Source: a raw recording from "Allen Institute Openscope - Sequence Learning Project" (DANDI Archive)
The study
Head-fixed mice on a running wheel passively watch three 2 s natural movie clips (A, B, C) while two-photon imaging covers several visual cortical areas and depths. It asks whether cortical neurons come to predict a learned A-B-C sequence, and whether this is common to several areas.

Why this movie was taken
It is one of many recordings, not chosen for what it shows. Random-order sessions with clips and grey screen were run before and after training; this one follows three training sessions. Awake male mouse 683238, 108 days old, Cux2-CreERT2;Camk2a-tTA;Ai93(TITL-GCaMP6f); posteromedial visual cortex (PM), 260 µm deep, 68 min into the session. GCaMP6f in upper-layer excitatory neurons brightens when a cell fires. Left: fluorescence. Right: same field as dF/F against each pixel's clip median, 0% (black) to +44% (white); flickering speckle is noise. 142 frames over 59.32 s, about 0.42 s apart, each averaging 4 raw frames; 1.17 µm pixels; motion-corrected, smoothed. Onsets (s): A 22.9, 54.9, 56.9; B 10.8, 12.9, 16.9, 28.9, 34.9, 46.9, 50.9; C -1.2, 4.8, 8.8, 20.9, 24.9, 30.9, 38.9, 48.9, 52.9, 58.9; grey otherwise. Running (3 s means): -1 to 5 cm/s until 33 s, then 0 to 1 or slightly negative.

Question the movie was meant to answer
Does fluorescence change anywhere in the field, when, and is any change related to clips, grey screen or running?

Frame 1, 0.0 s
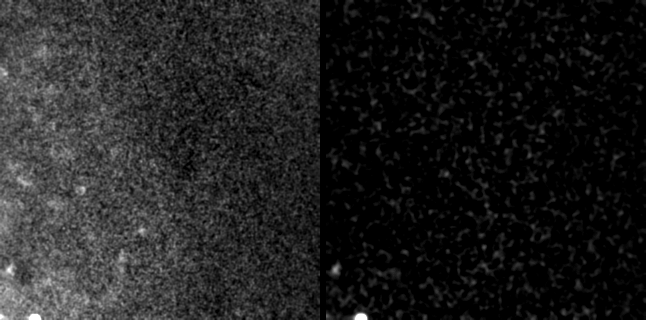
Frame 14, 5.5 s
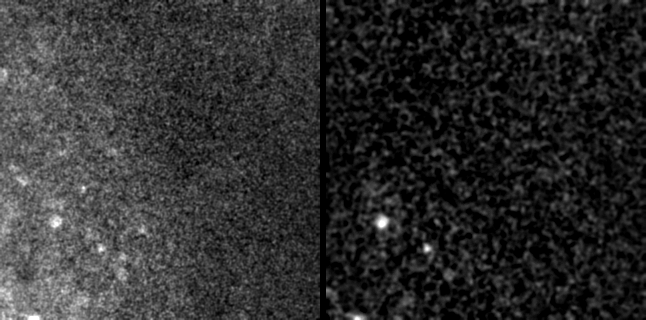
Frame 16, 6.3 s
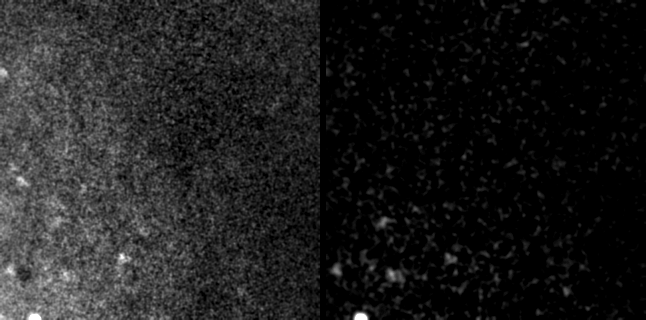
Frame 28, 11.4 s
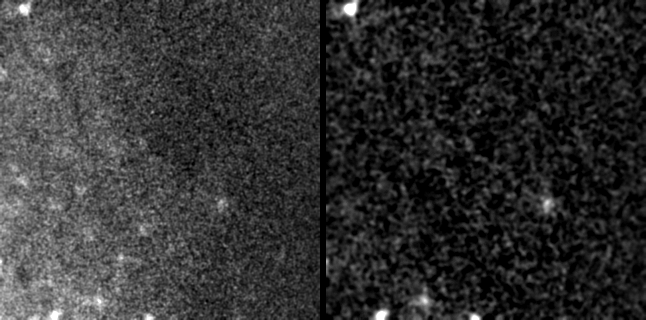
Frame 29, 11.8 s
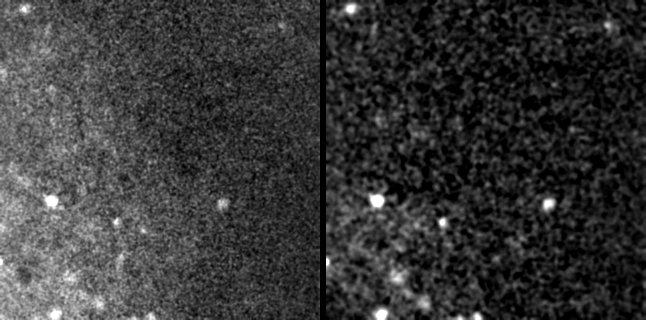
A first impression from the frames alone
The C-linked cell is reliably strong when C follows another clip but variable when C follows grey. Seen: the two weak responses (21.5 and 40.0 s) belong to Cs that follow grey. Two other grey-preceded Cs (4.8 and 8.8 s) gave strong responses. All four Cs directly preceded by a clip were strong: after A at 24.9 s, and after B at 30.9, 48.9 and 52.9 s. The trained B-to-C transition gave three of three strong responses, including the longest (50.1-51.7 s). Stillness alone does not explain weakness, because the longest response also came when the mouse was nearly still. Inference: preceding context may set gain through learned B-C facilitation, general clip-to-clip drive, or recovery and state effects. This bears directly on the sequence question. Limits: few trials; a clip before C also differs from grey in luminance and contrast history.

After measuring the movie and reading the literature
Edge cell's uneven response to film clip C
One mouse brain cell brightened all eight times that film clip C was fully shown, and its two weakest responses followed a blank screen, but with four trials each way this is no more than chance and ordinary trial-to-trial variation could give.

The test that would settle this, the same cell before and after training over many Cs, could not be run. What can be counted is one neuron at the lower edge of a posteromedial field. It brightens in 8 of 8 fully shown presentations of clip C, and of 41 regions it alone passes a C-selectivity shuffle. The first reader ranked its responses correctly: the two weakest peaks, 314 and 332, follow grey, while the four Cs that follow a clip peak at 441 to 519.

The step from ranking to context does not hold on these trials. The other two grey-preceded Cs reach 490 and 412. Both smallest of eight fall in the grey four by chance one time in five. Exact permutation gives p=0.11 for peak; the lowest of all variants is 0.057, uncorrected.

Several measurements lean the reader's way, and I report them. Every peak comparison favours clips. On the main trace the difference disappears when the level just before C is subtracted (p=0.86), because B had already lit the cell before two of the trials. But in never-saturated pixels around the cell that prior level is small and the rise still favours clips, by 25 to 100 units (p=0.11 to 0.60). Decay subtraction also leaves a positive, insignificant difference on the main trace. Leftover glow is therefore not shown to be the cause.

Could processing have made it? Display clipping covers up to 79% of the cell at peaks and hides differences rather than creating them; lowering the ceiling shrinks the gap. Averaging to 0.42 s frames can blunt short peaks such as the single-frame one at 21.5 s. In-plane shift is under one pixel; movement out of the plane is untested. The 60 s excerpt is what limits the trial number.

Nothing points to the trained step. The single A-to-C is the highest, and one grey-preceded C exceeds all three B-to-C. The 'longest' response runs into a B, and one equally long decays in grey. With grey before all four, this cell's responses to B were 458, 129, 108 and 233: large unevenness needs no change of context.

Of three other movies with any grey-preceded C, two show lower mean responses after clips and one, with a single grey trial, higher; the cell itself appears in neither same-mouse movie.

I infer ordinary variability, about 70% likely; its cause is untested. Variable responses to repeated movies are described in V1 (PMC8397750, opened). General clip history stays possible at about 16%, learned B-to-C facilitation at about 4%. Nothing new is established.

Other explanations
1. Learned B-to-C facilitation, about 4%. For: 3 of 3 B-to-C Cs not weak. Against: the one A-to-C (519) is the highest of all, and 1 of 4 grey-preceded Cs (490) exceeds all 3 B-to-C; decay-corrected B-to-C lies inside the grey range. The test it needs, before against after training, cannot be run: no pre-training movie of this field was offered.
2. General clip-to-clip drive or luminance/contrast history, about 16%. For: 0 of 4 clip-preceded Cs weak; direction survives in unsaturated pixels; in other5 most of the 11 selected ROIs (8 of 11) respond more after clips, with only one grey trial. Against: no significant test; the 41-ROI mean is slightly lower after clips here (0.66 against 0.73), other6 0.43 against 0.71, other2 0.71 against 1.16; among the 10 selected other2 ROIs 6 are slightly higher and 4 much lower after clips. Weak populations cannot exclude a one-cell effect.
3. Time since last C, about 4%: longer gaps go with weaker peaks (rho -0.58, p=0.13), but the 10 s gap gave 462.
4. Running, under 4% as sole cause: weak Cs occur with 3 s mean speed about 5 and 4 cm/s (20.9 s) and about 2 then 0 (38.9 s) (record). Pupil and gaze untested.
5. In-plane motion of an edge-cut cell: unlikely, shifts under 1 px. Out-of-plane motion untested.

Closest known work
Nearest opened: PMC8397750 (passages). V1 neurons answer natural movies in brief, well-timed episodes of variable size, and it states that stimulus-driven activity is highly variable across repeats within a session. Same: timed response, variable size. Differs: V1, one repeated movie, mainly across weeks. Left as new: nothing established; only an untested preceding-clip dependence in one PM cell.
PMC10849505 (opened by passages): ABCD grating sequences in V1 layer 2/3; no significant prediction-error response to substitution, more activity on omission, sparser after training. Same: learned order, upper layers, calcium. Differs: V1, 250 ms gratings.
PMC9981605 (opened by passages): V1 gain is larger for unexpected gratings, with adaptation from the preceding stimulus. Same: stimulus history. Differs: direction opposite to B-to-C facilitation; V1 gratings.
PMC12803279 (not opened, abstract): global context in V1 oddball sequences.
PMC8967903 (not opened, abstract): running effects differ in sign among visual areas.

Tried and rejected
Tests needed but impossible here: the same cell before training; many more Cs; pupil and gaze. A phase-correlation call failed on a library argument and was replaced by FFT cross-correlation. The first population scan failed its positive control by missing the edge cell, and its ROI numbers are not used; the rerun found the target. Same-mouse registration: in other6 the cell would lie at row 322, outside the 320-row field; in other4 at about row 317, where no such cell is visible, SD 9.7 against 35.6 display units here. Depths differ by 17 um (277 against 260), so this does not show that it was silent. My first draft leaned on carry-over from B; the never-saturated pixels do not support that, so it is withdrawn as the main reason.

